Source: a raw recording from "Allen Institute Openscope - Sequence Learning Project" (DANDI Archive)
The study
Head-fixed mice on a running wheel passively watch three 2 s greyscale natural movie clips (A, B, C) while multi-plane two-photon imaging records four visual cortical areas at two depths each. Training sessions repeat A-B-C for 50 min, then give 20 min of random order. The study asks whether cortical neurons come to predict a learned sequence, and whether several areas do so.

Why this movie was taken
It is one recording of many, not chosen for its content, and may be uneventful. Awake female mouse 703102 (141 days, Cux2-CreERT2;Camk2a-tTA;Ai93, GCaMP6f in upper-layer excitatory neurons), posteromedial visual cortex (PM), 257 µm deep, random-order part, 60 min into the session, two earlier training sessions on record. Left: fluorescence. Right: dF/F against each pixel's clip median, 0% black to +35% white; flickering speckle is noise. GCaMP6f brightens when a cell fires. 142 frames over 59.32 s, about 0.42 s apart, each averaging 4 raw frames; single plane, motion-corrected, cropped, smoothed; 1.17 µm pixels. Running speed 0 throughout. Onsets (s), 2 s each: A 2.8, 24.8, 32.8, 38.8, 40.8, 50.8, 54.8; B 0.8, 4.8, 10.8, 12.8, 30.8, 34.8, 42.8, 44.8, 56.8; C 18.8, 20.8, 28.8, 36.8, 46.8, 52.8; grey otherwise.

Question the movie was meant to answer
Which cells, if any, change in brightness, when, and is there any relation to the clips or grey screen?

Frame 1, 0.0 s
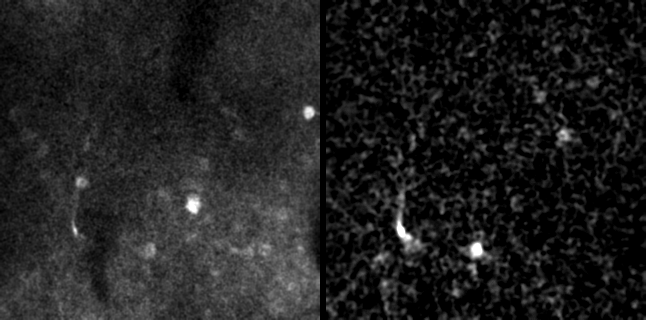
This is a sheet of upper-layer excitatory neurons in PM, a higher visual area fed by primary visual cortex and other cortical and thalamic inputs. When one of these neurons spikes, voltage-gated channels admit calcium, GCaMP6f binds it and brightens within about a tenth of a second, then fades over several hundred milliseconds, so bursts should show here but single spikes may not. Dark, unlabelled bands are probably blood vessels shadowing or crossing the plane. The experiment asks whether these cells respond to particular clips, now shuffled after repeated A-B-C exposure, so that any learned expectation is often violated.

The network is sparsely active on the grey screen, 0.8 s before clip B, with the mouse still. Calcium is raised in a thin process beside the lower vessel, probably a dendrite running partly within the plane, with a fainter patch at its lower end that may be its parent soma. A dim soma to its right is also well above its median, and another toward the upper right is weakly raised. The brightest somata in raw fluorescence barely register in dF/F: they are at their usual level, perhaps from strong expression or high resting calcium, so brightness alone does not mean firing. This activity precedes the first listed clip, so it may be spontaneous or left over from earlier events.

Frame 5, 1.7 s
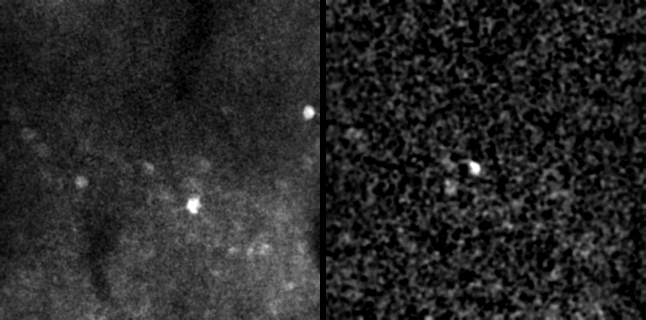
The earlier activity is running down, and a different neuron is becoming active during clip B. Calcium in the process beside the vessel and in the patch at its lower end falls together, as expected if they belong to one cell. It is still above median at 0.8 s and near background by 1.3 s, while the soma to its right is close to baseline by 0.8 s. With no sign of renewed spiking, this probably reflects calcium extrusion and GCaMP6f unbinding. Both declines began before clip B, so the clip did not trigger them.

By 1.7 s, 0.9 s into B, a previously quiet soma up and to the left of the brightest cell rises sharply, after a hint at 1.3 s barely above noise. It probably fired a burst. Visual input normally reaches PM within about 100 ms, so this looks late for a response to clip onset; a later feature of the movie could drive it, or the burst could be spontaneous. Repeats of B will test this. A neighbouring spot is only weakly raised, and the brightest somata stay at their usual level.

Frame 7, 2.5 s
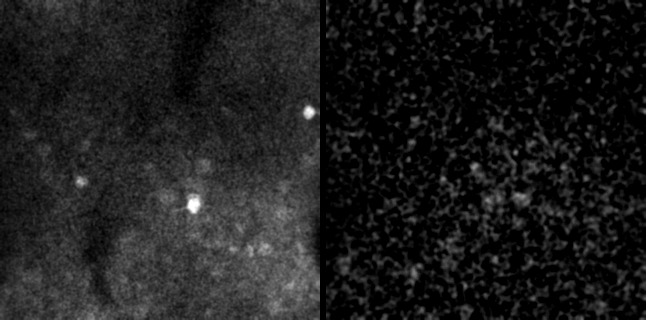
The neuron that burst during B is already recovering, with its calcium still high at 2.1 s and only faintly above median by 2.5 s, still within the clip. It therefore probably fired briefly, with no sustained spiking through B; the steep fall is compatible with extrusion and GCaMP6f unbinding. Its weakly raised neighbour has also faded, and a soma at the lower right edge is faintly raised at 2.1 s.

The brightest cell now departs from its usual level, but mainly along its upper edge, strongest at 2.1 s and weaker at 2.5 s. Spiking should raise calcium through the whole soma, so a slight shift of the tissue in depth, or a second cell overlapping that edge, is as likely as firing.

Fluorescence drops across the field by 2.5 s, and it drops over the unlabelled vessel as well as the labelled tissue. Most of the fall is therefore probably screen light leaking into the detector as the clip dims, so it is no evidence of inhibition. No population-wide somatic response to B is visible.

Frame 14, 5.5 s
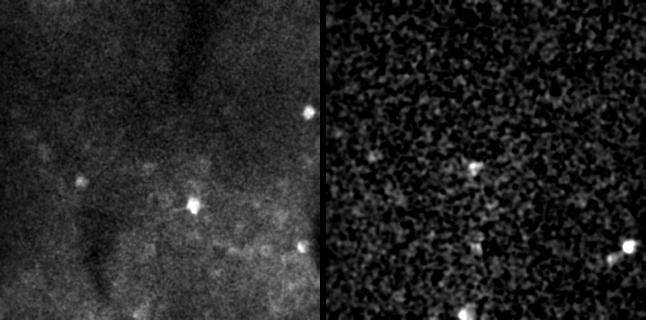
PM neurons fire one after another through clip A and into the second B, each in its own brief burst, with no shared surge. A soma just below the brightest cell jumps at 2.9 s, fades by 3.4 s and is gone by 4.2 s. Its rise falls so close to A's onset that 0.4 s sampling cannot separate a fast visual response from spontaneous firing. A soma to the right of the brightest cell is raised by 3.4 s, peaks at 4.2 s and is nearly recovered by 5.0 s, suggesting later or more prolonged spiking during A; a small soma below and right of the brightest cell is briefly raised at 4.2 s, 1.4 s into A.

Near the right-hand dark band, another soma is silent at 4.2 s, reaches the display limit at 4.6 s, 1.8 s into A, and stays high into B, which therefore did not start it. A smaller patch beside it keeps rising to 5.5 s while the soma falls, so it is more likely a neighbouring cell than the soma's own dendrite.

At 5.5 s, 0.7 s into B, the neuron that burst in the first B is active again after staying quiet through A. The similar delay makes a B-feature response more plausible, but two trials cannot exclude coincidence. A soma at the lower edge also rises. These local transients, with neighbours steady, fit firing better than depth shift.

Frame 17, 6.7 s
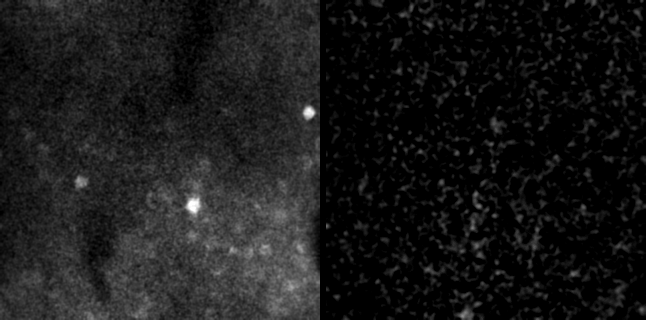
The neuron above and left of the brightest cell completes a second brief burst within B. Its calcium grows from 5.5 to 5.9 s, is faint by 6.3 s and gone by 6.7 s, so it is high about 0.7-1.1 s into the clip and recovered before the end. The first B gave much the same course, which strengthens the case for tuning to a mid-clip feature, though two trials remain few.

The soma by the right-hand dark band declines only gradually to 5.9 s, then falls steeply; either spiking continued past the end of A or a large calcium load took time to clear. The smaller source beside it is back near baseline by 5.9-6.3 s. The lower-edge soma also recovers, leaving a trace barely above noise. No new strong burst replaces these.

By 6.7 s fluorescence sinks across the field, as it did late in the first B, while the brightest cell keeps its outline. Dim tissue falls at least as much as densely labelled tissue, which fits changing screen light better than a loss of neuropil activity.

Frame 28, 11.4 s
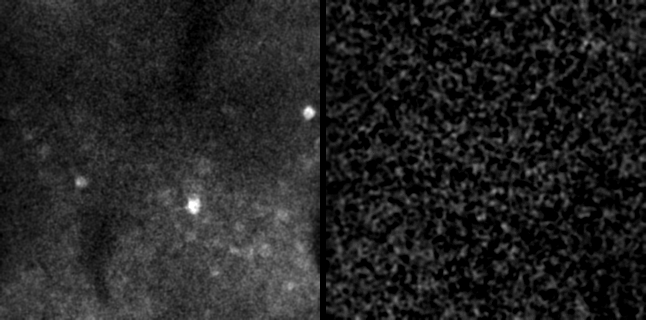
The network is mostly quiet through the 4 s grey interval (6.8-10.8 s), but one neuron fires without a clip. The lower-edge soma's last trace is gone by 7.6 s, and little stands above noise at 8.4 s. Up and to the right of the left-hand bright soma, a soma silent at 9.3 s jumps by 9.7 s, stays high at 10.5 s and is at baseline by 11.4 s. The fast rise and slower decay, with steady surroundings, fit a spontaneous burst rather than tissue movement. It lies about 50 µm from the neuron active in both B clips, so it is a different cell and leaves that cell's B tuning untouched. A small source at the lower right corner is raised from 9.7 to 10.5 s, but its place at the edge makes it less certain.

At 11.4 s, 0.6 s into the third B, no soma bursts, yet fluorescence lifts weakly across the whole field. The lift adds a similar amount to dim and to densely labelled tissue and also appears over the unlabelled vessel, which points to screen light rather than clip-driven neuropil input.

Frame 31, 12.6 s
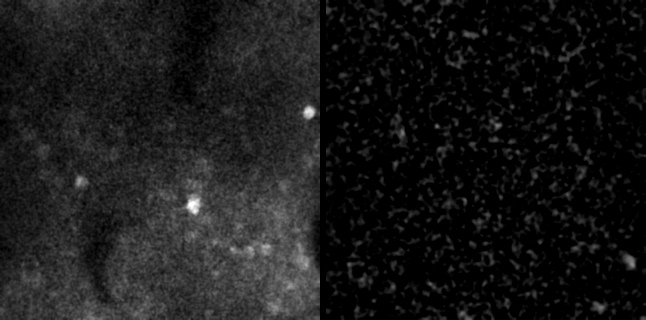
PM neurons again fire in a staggered sequence during the third B, but the two-trial B candidate stays silent. A soma to the right of the brightest cell rises by 11.8 s, stays up at 12.2 s and is back at baseline by 12.6 s. A soma at the lower right edge goes from a faint trace to a strong burst at 12.2 s, 1.4 s into the clip, and has largely faded 0.4 s later; the same spot was faintly raised 1.3 s into the first B, so it is a second, tentative B candidate. As the clip ends, a soma near the right-hand dark band rises, about 16 µm below the one that fired late in A and distinct from it.

The cell above and left of the brightest one shows no matching burst through the 0.7-1.1 s window, so its B tuning is at best unreliable. The brightest cell's upper edge and a thin process beyond it are slightly raised at 12.2 s, so a little depth movement remains possible.

By 12.6 s fluorescence falls across the field, as it did late in both earlier Bs, and again over the vessel too. This repetition fits a clip-locked change in screen light better than random drift.

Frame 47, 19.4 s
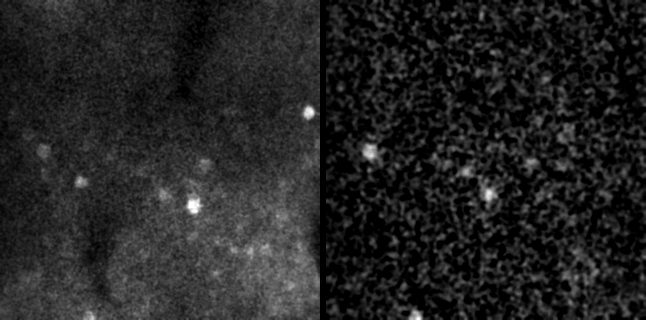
PM's strongest burst so far comes on the grey screen, not during a clip. A soma above and left of the left-hand bright soma is weakly raised from 15.6 s, 0.8 s after B ends, surges by 16.4 s, peaks at 16.8 s and is clearly lower by 19.4 s. Its long tail suggests prolonged spiking. No matching burst followed the earlier B-to-grey change, so spontaneous firing is likelier than an offset response. A right-hand soma also fires briefly at 15.6 s.

In the fourth B the neuron above and left of the brightest cell, silent in the third, is modestly active again at 13.0-13.5 s, up to 0.7 s in; it has now fired in three of four Bs. The lower-right-edge soma is raised again at 14.3 s, 1.5 s in, much as in the third B. One soma in the lower-right cluster is active at 13.9 s. Just below the dark-band soma that fired late in A, its neighbour is high at 14.7 s, 1.9 s in, as late in the third B, making that neighbour a tentative late-B candidate.

At 19.4 s, 0.6 s into the first C, a soma just left of the brightest cell, separate from the B candidate, and one at the lower edge are active. The field lifts over tissue and vessel alike, so some of the lift is screen light, but the densely labelled tissue rises more, leaving room for a small neuropil response.

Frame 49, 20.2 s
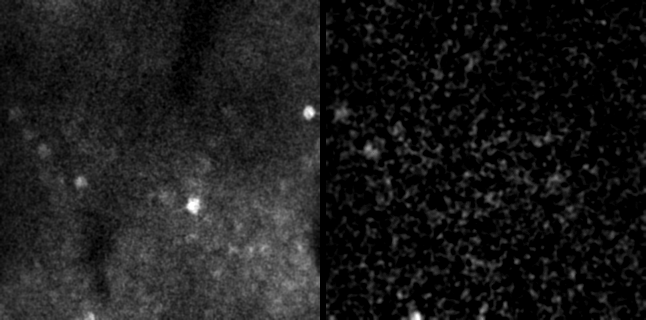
The early C activity turns over quickly in most of PM's responding cells, but two neurons keep their calcium up. The soma just left of the brightest cell, active 0.6 s into the clip, is only faint by 19.8 s and near baseline by 20.2 s, so it probably fired one brief burst. The lower-edge soma instead climbs to the display limit at 19.8 s and is still high at 20.2 s, 1.4 s into C, implying further spiking after 19.4 s. It lies about 50 µm or more from the lower-edge cells that fired in the second and third Bs, so it is a different neuron and says nothing against their B tuning.

The soma that burst on the grey screen is still fading more than 3 s after its peak, with a time constant near 1.4 s against about 0.6 s for the soma that fired during the first A. Some spiking probably continued into C, although a very large calcium load could also clear slowly. Near the left edge, another soma is weakly raised at 20.2 s, still tentative.

Fluorescence falls across the field by 20.2 s, as it did late in the first three Bs, and again over the unlabelled vessel. The drop therefore is not B-specific, and changing screen light is its likeliest main cause.

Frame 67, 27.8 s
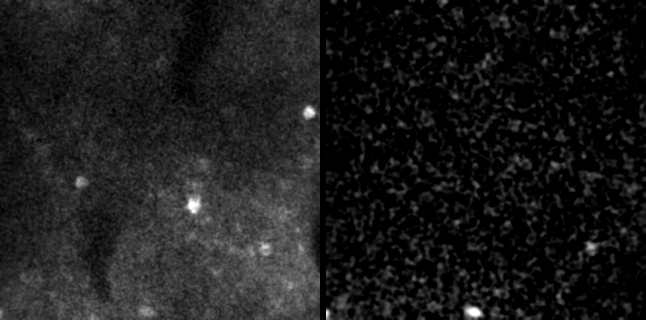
PM keeps passing activity between single neurons through the second C, grey and A, with hints of repeated timing. The soma just left of the brightest cell is weakly raised at 21.5 s, 0.7 s into C, much as at 19.4 s in the first C, while the lower-edge soma and the grey-screen burster decay to baseline by about 23 s. On grey, a right-hand soma jumps at 23.1 s, 0.3 s after C ends, with a weaker one nearer the edge, and is fading by 24.0 s; a response to C's offset or spontaneous firing would fit.

During A, the small soma below and right of the brightest cell is weakly up at 25.2 and 26.1 s, the latter 1.3 s in, close to its delay in the first A. At 26.5 s, 1.7 s in, the soma by the right-hand dark band rises, as it did late in the first A, and at 26.9 s its smaller neighbour joins it. The late-B events belonged to a different soma just below, so this cell has so far fired only around the end of A, in both As shown.

At 27.3-27.8 s, after A, another soma fires strongly at the lower edge, clearly apart from the C-active one. The field again lifts early and sinks late in C, as screen light would.

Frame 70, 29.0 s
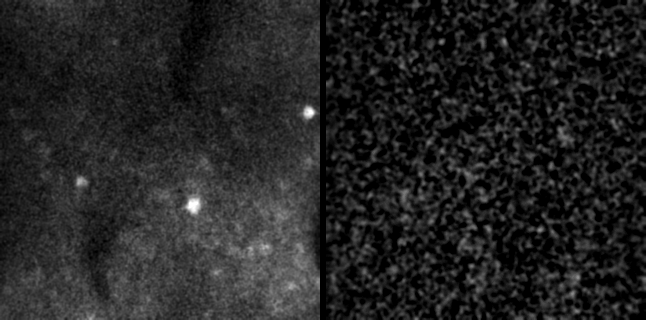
The grey-screen burst ends before the next clip begins, and PM enters the third C with no soma clearly firing. The strongly active lower-edge neuron is slightly weaker in dF/F at 28.2 s and close to background by 28.6 s. A decline within about 0.8 s fits calcium clearance and GCaMP6f unbinding after a short burst, unlike the prolonged tail of the earlier grey-screen burster. A weakly raised soma in the lower-right cluster fades alongside it. Both recover before C starts at 28.8 s, so the clip did not silence them.

At 29.0 s, only 0.2 s into C, fluorescence lifts weakly across the field while the somata keep their outlines, which argues against a large depth shift. The lift is absent at 28.6 s, so it appears within one sample of onset, and it is present over the unlabelled vessel as well as the tissue. Most of it is therefore probably screen light, with at most a small added neuropil response in the densely labelled tissue.

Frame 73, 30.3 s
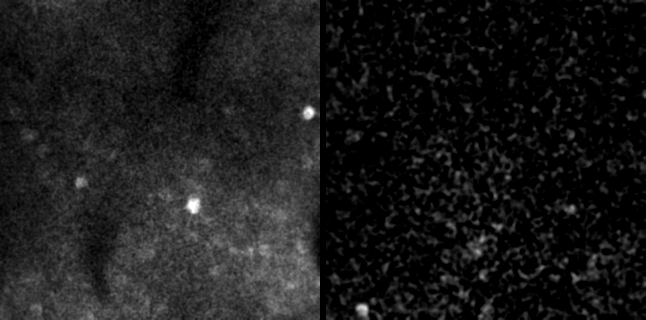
The third C recruits PM neurons with the strongest sign yet of repeatable timing. At 29.4 s, 0.6 s into the clip, the soma just left of the brightest cell is weakly raised, then lost in noise by about 30 s. It rose at about this delay in both earlier Cs and at no matching point in A or B, so a brief response to an early C feature is plausible, though two of the three signals are barely above noise.

A soma near the lower-left corner rises by 29.4 s and stays raised to 30.3 s, dipping slightly between. It lies more than 60 µm from the lower-edge cell of the first C and was silent in both earlier Cs, so this is not a repeat. A soma right of the brightest cell and a patch below it are only tentative.

The lift over the unlabelled vessel, probably screen light, has gone by 29.9 s, while the densely labelled tissue is still raised. That excess is consistent with a small neuropil response to C riding on the leaked light, without proving it.

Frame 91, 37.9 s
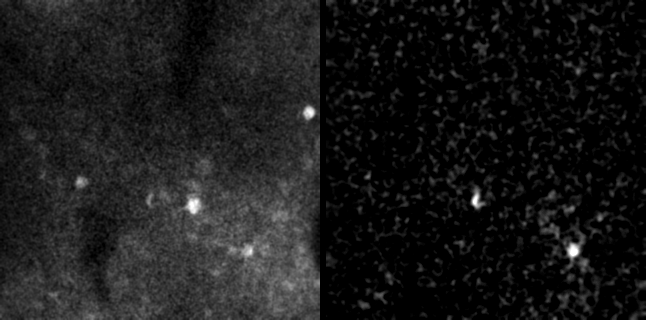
PM neurons keep firing in isolated bursts, but one cell again follows the end of A. At 34.5 s, 1.7 s into A, the soma by the right-hand dark band is strongly active; it reaches the display limit at 34.9 s with its smaller neighbour and both fade through 35.8 s, early in B. This is the third A of three in which the soma rises at about this delay, and it stayed silent at the end of both Cs and the other Bs that did not follow A. Its firing begins before A ends, so B did not evoke it.

The small soma below and right of the brightest cell is active at 34.1 s, 1.3 s into A, and again at 36.2-36.6 s, 1.4-1.8 s into B, so it keeps a similar delay under two clips rather than choosing one. A soma above the brightest cell bursts at 32.0 s, 1.2 s into the preceding B. The old B candidate is silent 0.8 s into that B, weakening its tuning further.

At 37.9 s, 1.1 s into C, a crescent-shaped source left of the brightest cell and a lower-right soma are strongly active. The crescent lies about 17 µm from the early-C candidate and fires later, so it is probably another cell. In both Bs the field lift is alike in dim and bright tissue at first, as added screen light would be.

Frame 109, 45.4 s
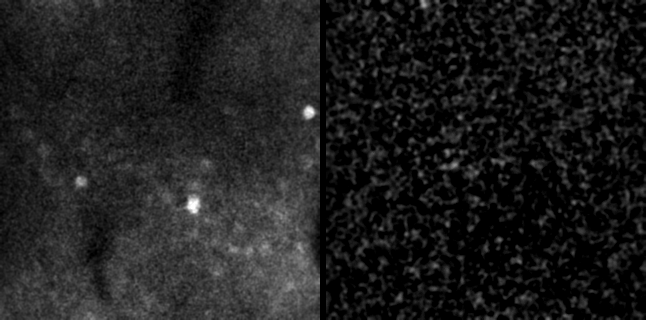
PM neurons continue to fire in turn across two As and two Bs, and the late-A pairing repeats. The lower-right soma peaks at 38.3 s, late in C, and fades through the first A, silent by 40.4 s; the crescent-shaped source is at baseline by 39.1 s. At 40.8 s, as that A ends, the soma by the right-hand dark band and its smaller neighbour are raised together. In the second A the soma rises again at 42.5-42.9 s, 1.7-2.1 s in, and the neighbour peaks slightly later, at 43.3 s. Both As therefore end with the same pair active, whether A or B comes next.

Other cells fire between these points: a soma beside the upper vessel at 41.2 s, one just right of the lower-right soma at 41.7 s, and one at the top edge at 43.3-44.2 s. The small soma below and right of the brightest cell fires at 42.1 s, 1.3 s into A, and at 44.2 s, 1.4 s into B, repeating its delay under both clips.

In the next B, at 0.6 s, no soma stands out clearly. The field lift there shows over the unlabelled vessel but not in the densely labelled tissue, fitting screen light.

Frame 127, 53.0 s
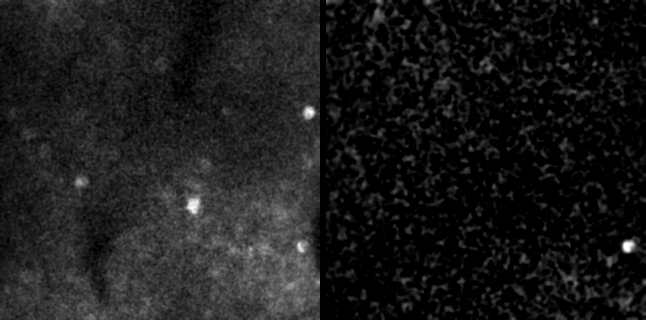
PM's neurons continue to fire one at a time, and this interval strengthens two clip-timing candidates. The soma by the right-hand dark band is high at 52.6 s, 1.8 s into A, and remains so at 53.0 s, 0.2 s into C. It has now become active around the end of every one of six As, whatever followed, so a response to late A content is the best-supported clip relation here. The smaller neighbour is only weakly raised this time.

A soma near the lower-left corner, silent at the end of B, is strongly active at 48.0-48.4 s, 1.2-1.6 s into C, and quiet by 49.2 s. It is the cell from the third C, and it was faintly raised about 1.5 s into the fourth, so a mid-to-late C response remains possible though unreliable.

Another right-hand soma bursts by 49.2 s, 0.4 s after C ends, and is faint by 50.5 s. The same cell fired 0.3 s after the earlier change from C to grey, so an offset response gains some weight against spontaneous firing. A soma above the brightest cell bursts at 51.3 s, 0.5 s into A, having also fired 1.2 s into one B, and is quiet by 53.0 s.

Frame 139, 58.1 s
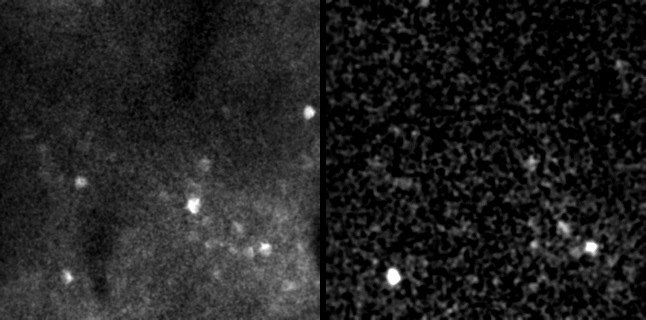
PM neurons close the clip with more isolated bursts, and the late-A cell completes its record. The soma by the right-hand dark band is faint by 53.9 s and gone by 54.7 s. It is silent 1.6 s into the next A, then clearly active at 56.8 s as A ends and fading at 57.2 s. It has therefore risen around the end of all seven As, and B and C contain only what carries over from a preceding A.

The lower-left C candidate is weakly active at 54.3 s, 1.5 s into this C, its usual part of the clip. A different soma, about 50 µm away, bursts strongly at 57.6-58.1 s, 0.8-1.3 s into B, and leaves the C candidate's tuning open. Late in C a dim soma just above the brightest cell fires; it is separate from the one, higher up, that burst in the previous A and is now only weakly raised.

A soma near the lower right edge bursts at 56.4 s, late in A, and a top-edge soma is active across the change to B. By 57.6-58.1 s a lower-right soma, weakly raised during A, fires strongly. Most firing is still sparse and unreliable, and a late-A response alone does not demonstrate sequence prediction.

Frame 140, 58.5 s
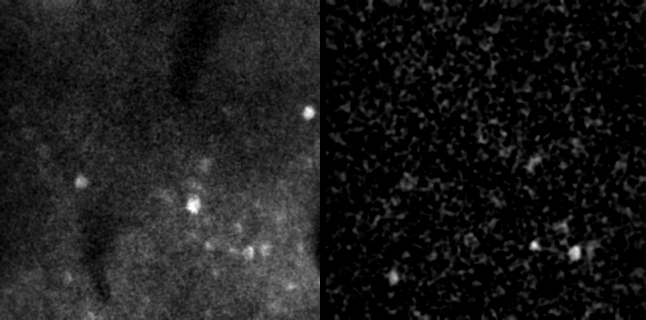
Activity passes between neighbouring PM neurons late in this last B, 1.7 s into the clip. In the lower-right cluster, the soma that was strongly active at 58.1 s drops to a faint trace, while the cell immediately to its left goes from weakly raised to strongly active. Both occupy their own fixed positions in raw fluorescence and the brightest cell stays in place, so these are two neurons rather than one displaced laterally. A smaller soma further left also strengthens; it is the cell that fired 1.3-1.4 s into several As and two earlier Bs, again in the second half of a clip. Both risers were already slightly raised, so their spiking probably began earlier and then increased.

The lower-left burster falls from the display limit to a weak signal, and another soma between the cluster and the brightest cell fades too, both probably by calcium clearance after brief bursts. The steep falls alongside a neighbour's rise leave a small depth shift possible. The swap does not show that one cell drives or suppresses the other. Fluorescence again sinks late in the clip, over the unlabelled vessel as well, as changing screen light would make it.

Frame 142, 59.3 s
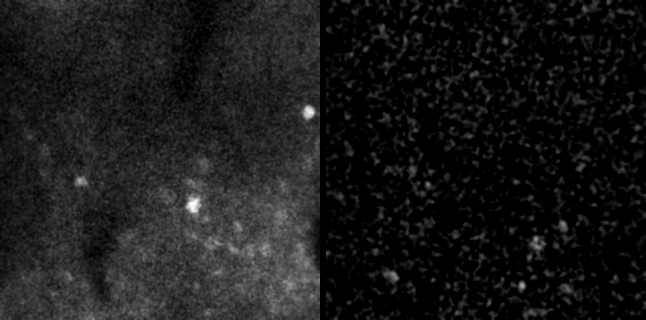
The activity from late in B runs down almost completely as the clip ends, and the recording closes with PM quiet on the grey screen. Both risers in the lower-right cluster, strong at 58.5 s, lose nearly all their signal by 58.9 s, 0.1 s into grey. GCaMP6f can fade that fast after a brief burst, but the lower-left burster drops out at the same time, so a small depth shift may add to the loss. Clip offset cannot be credited with silencing them.

By 59.3 s the lower-left soma is weakly raised again, and a few faint sources appear near where the smaller riser was. These could be renewed spiking. However, a thin process sharpens nearby, so tissue movement is at least as likely.

Overall, PM fires sparsely during clips and on grey. The exception to the irregularity is the soma by the right-hand dark band, which became active around the end of all seven As and at no other time in this minute.

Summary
PM's upper-layer excitatory neurons receive visual input from primary visual cortex and elsewhere. When they spike, calcium enters and GCaMP6f brightens; at population scale most single spikes are missed (PMC8060029), so mainly bursts show. Over this minute the labelled network fired sparsely, passing activity between single cells without a shared somatic surge. On the opening grey screen, a probable dendrite and a nearby soma were active, then faded before clip B began. Individual somata then burst during A and B (1.7-5.9 s), and at 6.7 s almost none stood above baseline. Firing continued on grey: one soma burst at 9.7-10.5 s, another peaked at 16.8 s with a tail into C, and a lower-edge neuron fired at 27.3-28.2 s. Amid this irregular firing, the soma by the right-hand dark band became active around the end of every A. Most bursts cleared within about a second. Small depth shifts may have altered some signals.

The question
Yes for one cell. The soma by the right-hand dark band rose 1.7-2.1 s after the onset of all seven As (4.6, 26.5, 34.5, 40.8, 42.5-42.9, 52.6 and 56.8 s), often with a smaller neighbour just after, and at no other time; what follows in B or C is carry-over. Late-B events by the band (12.6, 14.7 s) came from a different soma about 16 µm below. Weaker candidates are a lower-left soma in C (29.4-30.3, 48.0, 54.3 s, faint at 38.3 s, absent in the first two Cs), a faint early-C soma left of the brightest cell, and a B soma active in three of the first four Bs but none later. Many other somata fired with no consistent relation, including on grey. The whole-field lift and fall follow the clips but also appear over the unlabelled vessel, and the same mouse's field a week later shows a similar clip-locked pattern, so screen light explains most of it; densely labelled tissue adds a small excess, perhaps neuropil. Sequence prediction cannot be judged here.

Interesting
First, the late-A soma often starts before A ends and fires whether B, A, C or grey follows. It may encode late A content or, since A was trained to precede B, an expectation of B. Confidence in the A relation is high for this minute, low for the reason. In one minute of the same field a week later, the smaller neighbour fired about 1.9 s into two of five As and in no B or C, but the soma itself did not respond to A, so its tuning may drift or the plane may differ slightly. Showing A alone to untrained mice, and truncating A, would separate content from expectation.

Second, the soma that peaked on grey at 16.8 s decayed with a time constant near 1.4 s, against about 0.6 s for several other bursts. Prolonged spontaneous spiking is likely, but its trigger is unknown. Pupil and face recordings could test arousal.

Third, a right-hand soma burst 0.3-0.4 s after both changes from C to grey (23.1, 49.2 s) and not after the others. Two trials make this a hint only; many C-to-grey and C-to-clip transitions would test an offset response or an omitted-A signal.

Fourth, the brightest somata stayed near their usual level apart from brief changes at their edges. They may express much indicator, hold high resting calcium, fire tonically or be unhealthy. Depth stacks, nuclear-filling checks and targeted electrical recording would separate these.

